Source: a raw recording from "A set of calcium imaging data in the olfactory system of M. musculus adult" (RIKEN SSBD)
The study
In vivo two-photon calcium imaging at several levels of the adult mouse olfactory system, from sensory neurons to mitral/tufted cells. The collection was made to compare activity during nasal airflow (natural breathing, artificial sniffing or continuous flow) and during odors at several dilutions.

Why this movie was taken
It is one odor recording of many, in an anesthetized mouse. GCaMP3 (brighter when calcium rises) reports activity in mitral/tufted cells of the olfactory bulb, inferred to be dendrites in glomeruli. Odor and dilution, valeraldehyde 1:1000, are inferred from the label "Val1000". Stimulus times and airflow mode are not given, and there is no breathing trace. Both panels show the same 414 x 32 µm strip, 0.66 µm per pixel, enlarged 3x. Top: fluorescence, fixed contrast, lightly smoothed. Bottom: dF/F against the mean of 1-6 s, blurred 4 µm: black no change, red +30%, yellow +80%, white +150% or more, blue -25%, cyan -50%. There are 488 frames, 0.082 s apart, each the mean of 2 scans, covering 0.0-39.9 s. Detector offset was not subtracted, and motion and bleaching were not corrected. The file was not chosen for its content and may be uneventful.

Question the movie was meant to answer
Does calcium in this strip change during the recording, and if so when, where and in which direction?

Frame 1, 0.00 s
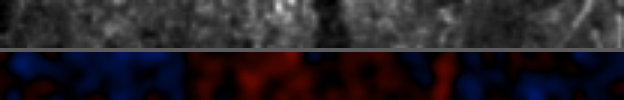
Mitral and tufted cells are the output neurons of the olfactory bulb, and each typically sends one apical dendrite into a single glomerulus. There, axons of sensory neurons sharing one odorant receptor release glutamate onto the dendritic tuft, while periglomerular and short-axon cells supply inhibition. Calcium enters the tuft through glutamate receptors and voltage-gated channels, so GCaMP3 reports excitation, smoothed over a few hundred milliseconds. Because airflow itself can drive sensory neurons, activity often follows breathing even without odor. The recording asks which glomeruli valeraldehyde, an aliphatic aldehyde, excites or suppresses.

The strip crosses finely mottled neuropil, probably the tufts of a few neighbouring glomeruli. A narrow dark gap interrupts it, perhaps a blood vessel or unlabelled tissue between glomeruli, and a thin, oblique bright process near one end is probably a labelled dendrite.

The tissue looks close to rest. Neuropil on both sides of the gap lies modestly above its 1-6 s mean and the outer regions slightly below, all well short of a strong response. This regional pattern could reflect differing phases of ongoing, airflow-linked activity, but one frame cannot separate that from noise or slight movement, and odor timing is unknown.

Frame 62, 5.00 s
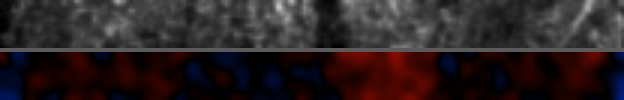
The tufts are fluctuating around rest to a steady beat of about 3 cycles per second, with no sustained response in any region. Every block shares the beat, swinging by roughly 4-9% from trough to crest. The rate would suit breathing or imposed sniffing; in other anesthetized mice, GCaMP3 signals from mitral/tufted glomeruli carry power at the breathing rate, 2-5 Hz, even before odor [PMC4429559].

The block on one side of the dark gap, roughly 85 µm wide, crests consistently about 50-60 ms before its neighbours. Movement alone should affect the whole strip at one moment, so part of the beat is probably airflow-driven calcium whose timing belongs to each block. That and its sharp borders suggest a single glomerulus. The tissue also shifts very slightly with the beat, so breathing movement probably contributes.

At 5.00 s the block across the gap, about 75 µm wide, stands roughly 9% above its mean for one sample, near the top of a cycle. This is a flicker rather than a burst. Beneath the beat, slow changes stay within about 6%.

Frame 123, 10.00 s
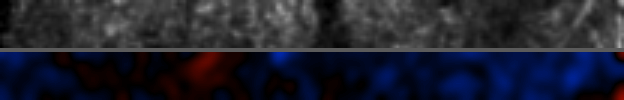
The glomerulus beside the dark gap settles into lower activity from about 6.8 s, while its neighbours keep beating around rest. Averaged over each cycle, its gap-side half falls to about 8-10% below its mean by 8 s and stays 5-10% low. The far half is only 4-6% low and has returned to its mean by 10.00 s, so recovery is partial.

The bordering neuropil away from the gap is 2-5% above its mean at 7.5-8.5 s, and neuropil across the gap stays near its mean. A strip-wide focus shift or bleaching is therefore a poor explanation. A dip confined to one glomerulus could mean that periglomerular or short-axon cells are inhibiting its tufts, or that its airflow-driven input has weakened. Basal glomerular activity also depends on centrifugal cholinergic input, at least in awake mice [PMC13116878], so a change in brain state could contribute. Whether odor caused it is unknown.

The dip beyond the gap at 10.00 s, where the oblique process also dims, is a trough of the shared beat, not a separate event.

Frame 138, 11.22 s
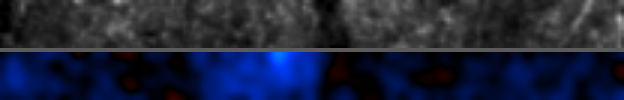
The glomerulus beside the dark gap loses calcium again and more deeply, in a second step near 11.1 s. Its gap-side half never recovered, staying 6-10% low through 10.98 s, and reaches about 15-17% below its mean at 11.14-11.22 s. The far half hovers at or just below its mean, then drops to about 12% low at 11.22 s. A small patch in the gap-side half is lowest, about 25% down.

The rises in neuropil on both sides at 10.16 and 10.41 s, and the dips at 10.65 and 10.98 s, are crests and troughs of the shared 3-per-second beat. Averaged over that beat, the neighbours are close to their means while this glomerulus steps down, which favours a local loss of drive. Its mitral and tufted cells are probably receiving less sensory input, more periglomerular or short-axon inhibition, or both. GCaMP3 cannot separate these, and an odor trigger remains unproven. The small patch could also include a structure shifting slightly out of focus.

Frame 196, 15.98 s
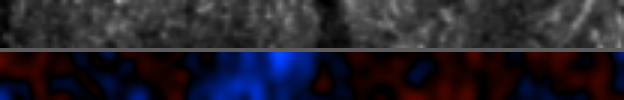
The glomerulus beside the dark gap is now held in a sustained low-calcium state. Averaged over the beat, its gap-side half stays about 13-15% below its mean from 11.22 to 15.98 s, and its far half about 6-10% low. Neuropil on both sides stays within about 5% of its mean; its rise at 14.42 s and fall at 13.60 s are only opposite phases of the shared beat. GCaMP3 recovers within about a second, so a deficit this long needs a continuing cause. The tufts are probably receiving less tonic sensory input, or steady inhibition from periglomerular or short-axon cells. Odor-evoked suppression is possible, but without stimulus timing that remains a guess.

The shallower edge farther from the gap may mix in processes from the neighbouring glomerulus. The small patch stays lowest, about 24% down. It may be a more strongly suppressed dendrite, or one slightly out of focus; lateral drift so far is under half a micrometre, too little to explain the whole block. No neighbour shows sustained excitation.

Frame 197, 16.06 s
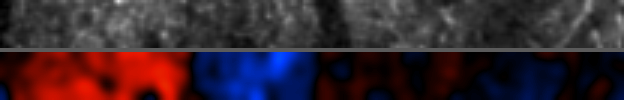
The glomerulus bordering the suppressed one, on the side away from the dark gap, has just been strongly excited. Its neuropil was near its mean at 15.98 s, but 82 ms later most of a block roughly 115 µm wide is about 15-25% above it, the largest block-wide rise so far, and the raw fluorescence brightens too. So fast and widespread a jump probably reflects a synchronous volley from its sensory neurons, shared by coupled mitral and tufted tufts. It far exceeds a normal crest of the breathing-rate beat. One small dark spot stays near its mean, perhaps unlabelled tissue.

The rise stops sharply at the suppressed glomerulus, which stays about 10-13% low, while neuropil across the gap barely changes. That border argues against movement and supports two separately driven glomeruli. The suppression began seconds earlier, so this burst cannot have started it. If odor is arriving only now, odor-evoked suppression becomes unlikely. Whether this is an odor onset or a single inhalation-driven burst depends on persistence or repetition.

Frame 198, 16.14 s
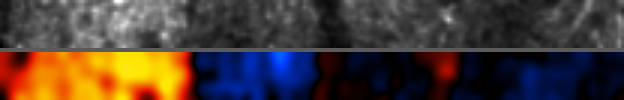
The excited glomerulus is still recruiting: its calcium signal roughly triples in 82 ms, from a mean of about 20% above rest to nearly 60%, and raw fluorescence brightens with it. Growth across two samples rules out single-frame noise. Its tufts are probably still receiving sensory glutamate, with voltage-gated calcium entry and GCaMP3's own lag adding to the climb. The half nearer the suppressed glomerulus rises most, about 65% against 50%, while the far margin lags, perhaps because of uneven input or because tufts thin out there. The spots that had stayed near their means now rise too, though some less, so they probably contain labelled dendrites rather than only unlabelled tissue.

The suppressed glomerulus remains about 9-13% low, no deeper than before, so strong excitation next door has neither spread into it nor visibly inhibited it further. At the far edge of the glomerulus across the gap, one small spot brightens to about 10% while the neuropil around it does not, possibly a single process or a flicker.

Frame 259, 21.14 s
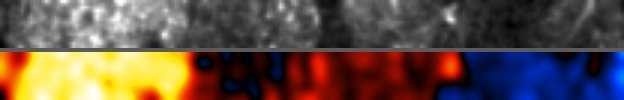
The glomerulus bordering the suppressed one has entered a sustained response, so the jump at 16.06 s was an onset, probably of odor-driven input. Its mean passes 100% by 16.30 s, peaks at 135% or more around 16.5-16.9 s and eases to about 100% by 21.14 s. Sensory glutamate is probably still arriving, with adaptation or inhibition trimming it. Its share of the 3-per-second beat now crests about 60-70 ms earlier than before, so odor changes the timing of its activity as well as its strength, as in other work where mitral cells shift timing with odor [PMC7378796].

The glomerulus across the gap starts about 0.4 s later, peaks near 57% at 16.88 s, halves by 17.78 s, then stays about 10% raised. Its input may adapt faster, or periglomerular inhibition may curtail it. The spot at its edge rises with the first glomerulus instead and stays high, so it is probably a separate process.

The suppressed glomerulus stays low until about 18.3 s and reaches its mean near 19.7 s. Suppression that precedes the onset and lifts during it is unlikely to be odor-evoked. Neuropil beyond the responders sinks to about 10% low, perhaps through lateral inhibition. The tissue also slides by about 1 µm, which could distort the narrow edges, including the suppressed glomerulus's gap-side margin.

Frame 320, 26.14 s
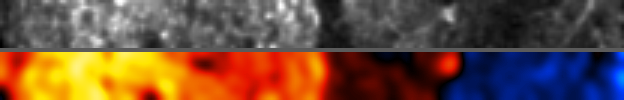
The formerly suppressed glomerulus has swung into excitation just as its strongly driven neighbour begins to fade. Over four seconds its tuft drifts up, its gap-side half from about 7% to 24% above its mean and its far half from 4% to 19%. Then it steps up to about 35-40% at 26.05-26.14 s, and raw fluorescence brightens too. The neighbour declines slowly, to about 80-90% on average, then drops to about 70% in the same two samples. Opposite changes across a shared border argue against movement.

The simultaneous steps could mark odor offset, about 10 s after onset: sensory drive to the neighbour weakens while mitral and tufted cells beside it are released from inhibition. The slow rise before them needs another cause, such as delayed input or gradually fading inhibition. A few samples cannot show that the step persists.

The glomerulus across the gap stays about 10% raised throughout. Neuropil beyond it remains low, easing gradually from about 10% to 5% below its mean. Its partial recoveries at 23.60 and 25.32 s are crests of the shared beat, so any inhibition there may be steady.

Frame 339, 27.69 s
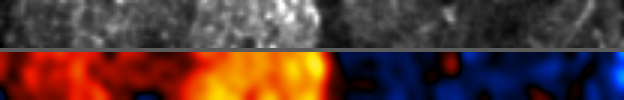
The strongly driven glomerulus is losing its excitation in two steps, so its odor-driven input is probably ending. The fall that began at 26.05 s takes it to about 55% by 26.5-26.9 s. It rebounds to about 60-75% at 27.20 s, then falls to about 40% at 27.45 s and 15-25% at 27.69 s. The drive may falter over successive breaths as odor clears, before failing more completely; inhibition could add to the cut, and GCaMP3 lag slows the visible decay. The half nearer the formerly suppressed glomerulus drops lowest.

That neighbour holds its new level of about 30-45% until 27.20 s, confirming the step at 26.14 s as sustained, then climbs to 55-60% as the driven tuft collapses. Both of its steps therefore accompany drops next door, which fits release from inhibition by the driven glomerulus. Timing alone cannot exclude an independent, delayed input, and its slow earlier rise came before either drop.

The glomerulus across the gap falls from about 10% to its mean by 27.0 s and slips slightly below it, so its weak response ends too. Neuropil beyond it only follows the shared beat.

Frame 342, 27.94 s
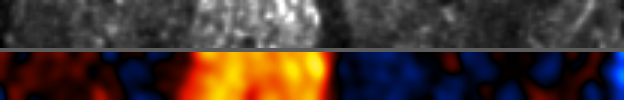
The strongly driven glomerulus has almost finished switching off: its calcium falls frame by frame from about 15-25% above its mean to within a few percent of it. From the rebound at 27.20 s the collapse takes about 0.75 s and is nearly linear. GCaMP3's own decay constant is reported as roughly 150 ms from high calcium [PMC4429559], so excitatory drive probably shut down over about two breathing-rate cycles rather than in one instant, although calcium clearance also slows the fall. The part nearer the formerly suppressed glomerulus gets there first and ends in places slightly below its mean, where inhibition may add to the loss of drive, though bleaching could also account for so small a deficit.

The formerly suppressed glomerulus stays excited at about 60% on average, edging up only slightly. Its rise levels off from 27.77 s while its neighbour is still falling, so its activity does not simply mirror the neighbour's decline. Release from inhibition may contribute, but its mitral and tufted cells probably have a continuing excitatory drive of their own.

Across the gap, the glomerulus remains about 5% below its mean; neuropil beyond it only flickers.

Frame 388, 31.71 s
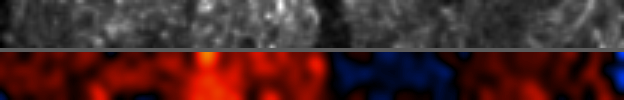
The formerly suppressed glomerulus is now losing its late excitation, in two phases. Its tuft holds near 55-62% above its mean until about 28.8 s, falls to about 40-45% by 29.2 s, then declines slowly to roughly 20-30% at 31.71 s, highest in the part next to the strongly driven neighbour. The slow phase outlasts GCaMP3's own decay, so some excitatory drive probably persists, as weakening sensory input or waning release from inhibition.

The strongly driven glomerulus slightly overshoots its return to rest: averaged over the beat it is about 4-9% low at 28.5 s, back at its mean by about 30 s, and about 10% above it at 31.71 s. This recovery makes bleaching a poor explanation for the deficit; brief post-response inhibition or reduced tonic input fits better. Its rhythmic crests have also moved back into step with the neuropil beyond the gap, so the odor-linked timing shift has ended.

Across the gap, the glomerulus stays about 8-12% low, then eases to about 5% low from 31.3 s, just as the strongly driven one rises. Neuropil beyond it is slightly above its mean, arguing against a strip-wide focus shift.

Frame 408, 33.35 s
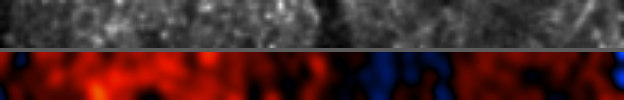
The formerly suppressed glomerulus keeps losing its late excitation, and the part by the dark gap fades fastest. Averaged over the 3-per-second beat, its gap-side half falls from about 20% to 10% above its mean and the part bordering the strongly driven neighbour from about 30% to 20%. The peak at 32.28 s is a crest of that beat, as high as those just before it, so it needs no fresh burst of input. Waning sensory drive, or the return of inhibition, would explain the decline. The gap-side half had the same rhythm and nearly the same timing as the rest, so both halves still behave as one glomerulus with uneven drive.

The strongly driven glomerulus rises gradually, from about 8-10% to 15% above its mean, with a crest of about 18% at 33.35 s. It may be regaining tonic or airflow-driven input, although slow focus drift could also produce so small a change. Across the gap, the glomerulus stays about 5% low, with the deeper samples at beat troughs. Neuropil beyond it follows the beat slightly above its mean.

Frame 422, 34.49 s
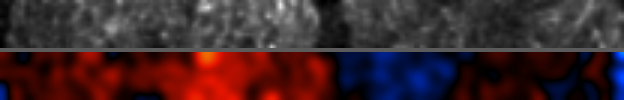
The strongly driven and formerly suppressed glomeruli now show slow swings in partial opposition, about 5% in size, beneath the 3-per-second beat. The formerly suppressed tuft rises to a slow peak near 33.8 s, falls by 34.25 s, most clearly in its gap-side half, and is climbing again at 34.49 s. The driven tuft does the reverse around 34.25 s, reaching about 20% on average while its neighbour dips to 14% beside it and 6% near the gap. Mutual inhibition or alternating input could produce this; with only about one full exchange, neither can be chosen.

Much of the sample-to-sample exchange has a simpler source: the formerly suppressed glomerulus crests about 60-70 ms, nearly one sample, before the driven one in every cycle. The drops in the driven tuft at 33.51 and 34.49 s are partly this beat. GCaMP3 can follow such a rhythm partially, so calcium and breathing movement probably both contribute.

Across the gap, the glomerulus briefly reaches 2-3% above its mean at 33.6-33.9 s, then sinks to about 4% low: its reduced activity has nearly ended.

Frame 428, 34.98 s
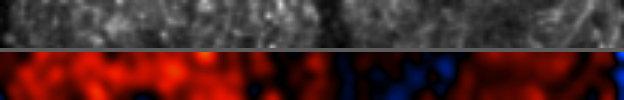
The formerly suppressed glomerulus completes another slow swing beneath the shared beat. Its part next to the driven tuft peaks at about 34% at 34.57 s and settles near 17-20% by 34.90-34.98 s, while the gap-side half falls from about 20% to 6%. The strongly driven tuft moves the other way only slightly, from a beat-averaged 13% to 15%; its 20% at 34.98 s is mostly a crest of the beat. Both halves of the formerly suppressed glomerulus fall together, so the change is local to it: probably a brief surge of excitatory input, or a brief lapse of inhibition. Its last slow peak came about 0.8 s earlier, too few repeats to call this a rhythm.

The rises at 34.57-34.66 and 34.90 s, with the dip between them, are one cycle of the shared 3-per-second beat, even beyond the gap's glomerulus. This resembles breathing-linked activity mixed with slight movement, as it has throughout. Across the gap, the glomerulus follows the beat while averaging only about 3% low.

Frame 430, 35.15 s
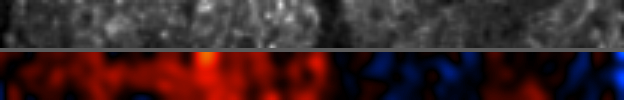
Nothing new begins in these two samples; the tissue moves through part of one beat. The strongly driven tuft slides from about 20% above its mean at 34.98 s to 13% and then 10%, and neuropil beyond the gap's glomerulus falls with it, as it does in every cycle. The gap-side half of the formerly suppressed glomerulus stays near 5% at 35.07 s and rises to about 12% at 35.15 s, and the part bordering the driven tuft climbs from about 16% to 23%, both with brighter raw fluorescence.

That early rise is expected, because this glomerulus has crested 60-70 ms ahead of the driven one from cycle to cycle. It therefore needs neither a fresh volley nor release from inhibition triggered by the neighbour's fall. The regular lead probably reflects sensory input or local inhibition arriving at a glomerulus-specific phase of the airflow cycle, although no breathing trace can confirm this.

Across the gap, the glomerulus is about 1-2% low on average and patchy, with no renewed response.

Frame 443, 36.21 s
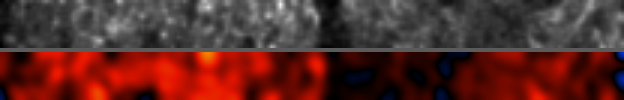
The formerly suppressed glomerulus dips and recovers on its own, while the strongly driven one stays mildly raised. Averaged over the beat, the driven tuft holds about 13-16% above its mean. The part of its neighbour beside it falls from about 22% to 10% by 35.72 s, then climbs to about 24% at 36.21 s, and the gap-side half follows from 14% to 7% and back to 11%. Because only this glomerulus makes the dip, its excitatory input probably weakened briefly or local inhibition rose. The driven tuft does not rise as it falls, so steady mutual opposition is unlikely.

The shared rises at 35.56, 35.89 and 36.21 s and the dips at 35.72 and 36.05 s are successive beats at about 3 per second. They involve every block, including the neuropil beyond the gap's glomerulus, and probably mix airflow-locked calcium with slight breathing movement.

Beneath the beat, the ranking persists. Both response glomeruli stay raised, probably from residual excitatory drive, while the one across the gap is now within about 2% of its mean. No new sustained response has begun.

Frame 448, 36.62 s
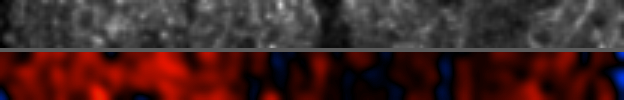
The formerly suppressed glomerulus gives back its last slow rise, while the strongly driven one hardly changes. Averaged over the beat, the part bordering the driven tuft eases from about 24% to 16% above its mean and the gap-side half from about 11% to 6%, with small patches there reaching its mean or below by 36.62 s. Both halves fall together, so its drive has probably weakened slightly as a whole. The gap-side half is lower because its late excitation had already faded further. The driven tuft moves only from about 16% to 14%.

The dip at 36.38 s and the rise at 36.54 s are again one shared beat, and the formerly suppressed glomerulus fails to rise at 36.54 s largely because its own crest came a sample earlier.

Across the gap, the glomerulus averages about 4-5% above its mean around 36.4-36.5 s, its highest in several seconds, then returns toward its mean. This is too small and brief to call a response.

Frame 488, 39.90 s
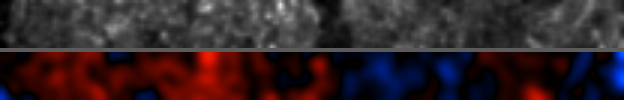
The recording ends with the glomeruli still slightly unequal, about 12 s after the strongly driven one switched off. That tuft averages 12-18% above its mean and eases to about 8-10% at 39.90 s. The part of the formerly suppressed glomerulus next to it stays at about 15-20% for most of the interval, and its gap-side half at about 4-8%. All probably keep some extra tonic or airflow-driven input, although slow focus drift could shift such small levels.

One slow exchange recurs near 38.1 s: the formerly suppressed glomerulus sinks to about 8% and 1% in its two parts while the driven one rises to 18%, then it recovers by 39.0 s as the driven one falls to 12%. Alternating drive or mutual inhibition could explain it, but such exchanges are irregular.

Across the gap, the glomerulus drifts to about 5% low near 38.4 s and is back near its mean by 39.7 s. Its deeper samples, including 39.90 s, are troughs of the 3-per-second beat, which continues in every block to the end. No new sustained response begins.

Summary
Sensory axons sharing one receptor excite mitral and tufted tufts within a glomerulus, while periglomerular and short-axon cells inhibit them; GCaMP3 reports the resulting dendritic calcium. The blocks I call glomeruli are inferred from where neuropil changes together.

A beat of about 3 cycles per second runs through every block from start to end, probably breathing or imposed airflow. The glomerulus beside the dark gap fell below its mean from about 6.8 s, more deeply from 11.1 to 18.3 s. At 16.06 s its neighbour jumped by about 20%, passed 100% by 16.30 s, declined slowly, then fell in two steps, at 26.05 and 27.3 s, reaching rest at 27.94 s. This is probably an odor response of 10-12 s. The glomerulus across the gap began 0.4 s later, reached 57%, halved by 17.78 s, stayed about 10% raised until 26.5 s and then dipped below its mean.

The formerly suppressed glomerulus reversed: about 20% up by 25 s, it stepped to 35-40% at 26.14 s and to about 60% around 28 s, then decayed. At the end the two response glomeruli remained mildly raised.

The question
Yes: calcium changes, and the movie clearly shows when, where and in which direction for the large responses. The frame at 16.06 s shows excitation beginning in one glomerulus beside a suppressed one; the frame at 27.69 s shows the first fading while the second is strongly raised. Their sharp border and opposite directions argue against movement or bleaching. The brief rise across the gap is also convincing.

Changes of a few percent are answered only partly, because they mix the beat, slight movement and a sideways drift of about 1 µm. Unsubtracted offset makes the percentages underestimates. Stimulus times are not given, but a benzaldehyde recording of the same strip starts at about 16.5 s and fades from about 26.3 s, in other neuropil. This supports an odor lasting roughly 10 s; attribution to valeraldehyde remains inference.

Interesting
1. The beat differs in timing between glomeruli. The one beside the gap normally crests about 50-70 ms ahead, and the strongly driven one moved 50-70 ms earlier during its response, then returned. A smaller advance occurs in the neuropil driven by benzaldehyde. Movement alone should not do this, so odor may shift the airflow phase of activity. I am confident of the shift, unsure how much is neural. Recording airflow, and stopping it, would test this.

2. The formerly suppressed glomerulus rose slowly before its neighbour faltered, but both of its steps coincided with the neighbour's drops. Release from inhibition fits the steps; delayed input or fading inhibition could explain the ramp. Blocking GABA receptors locally while imaging sensory axons and tufts together would test it.

3. Its suppression began 9 s before the neighbour's onset and lifted during that response. With benzaldehyde a similar dip deepened only after onset, so the early drop may be spontaneous or reflect airflow or brain state. I am confident of the drop, not its cause. Blank trials with recorded airflow would show whether it recurs.

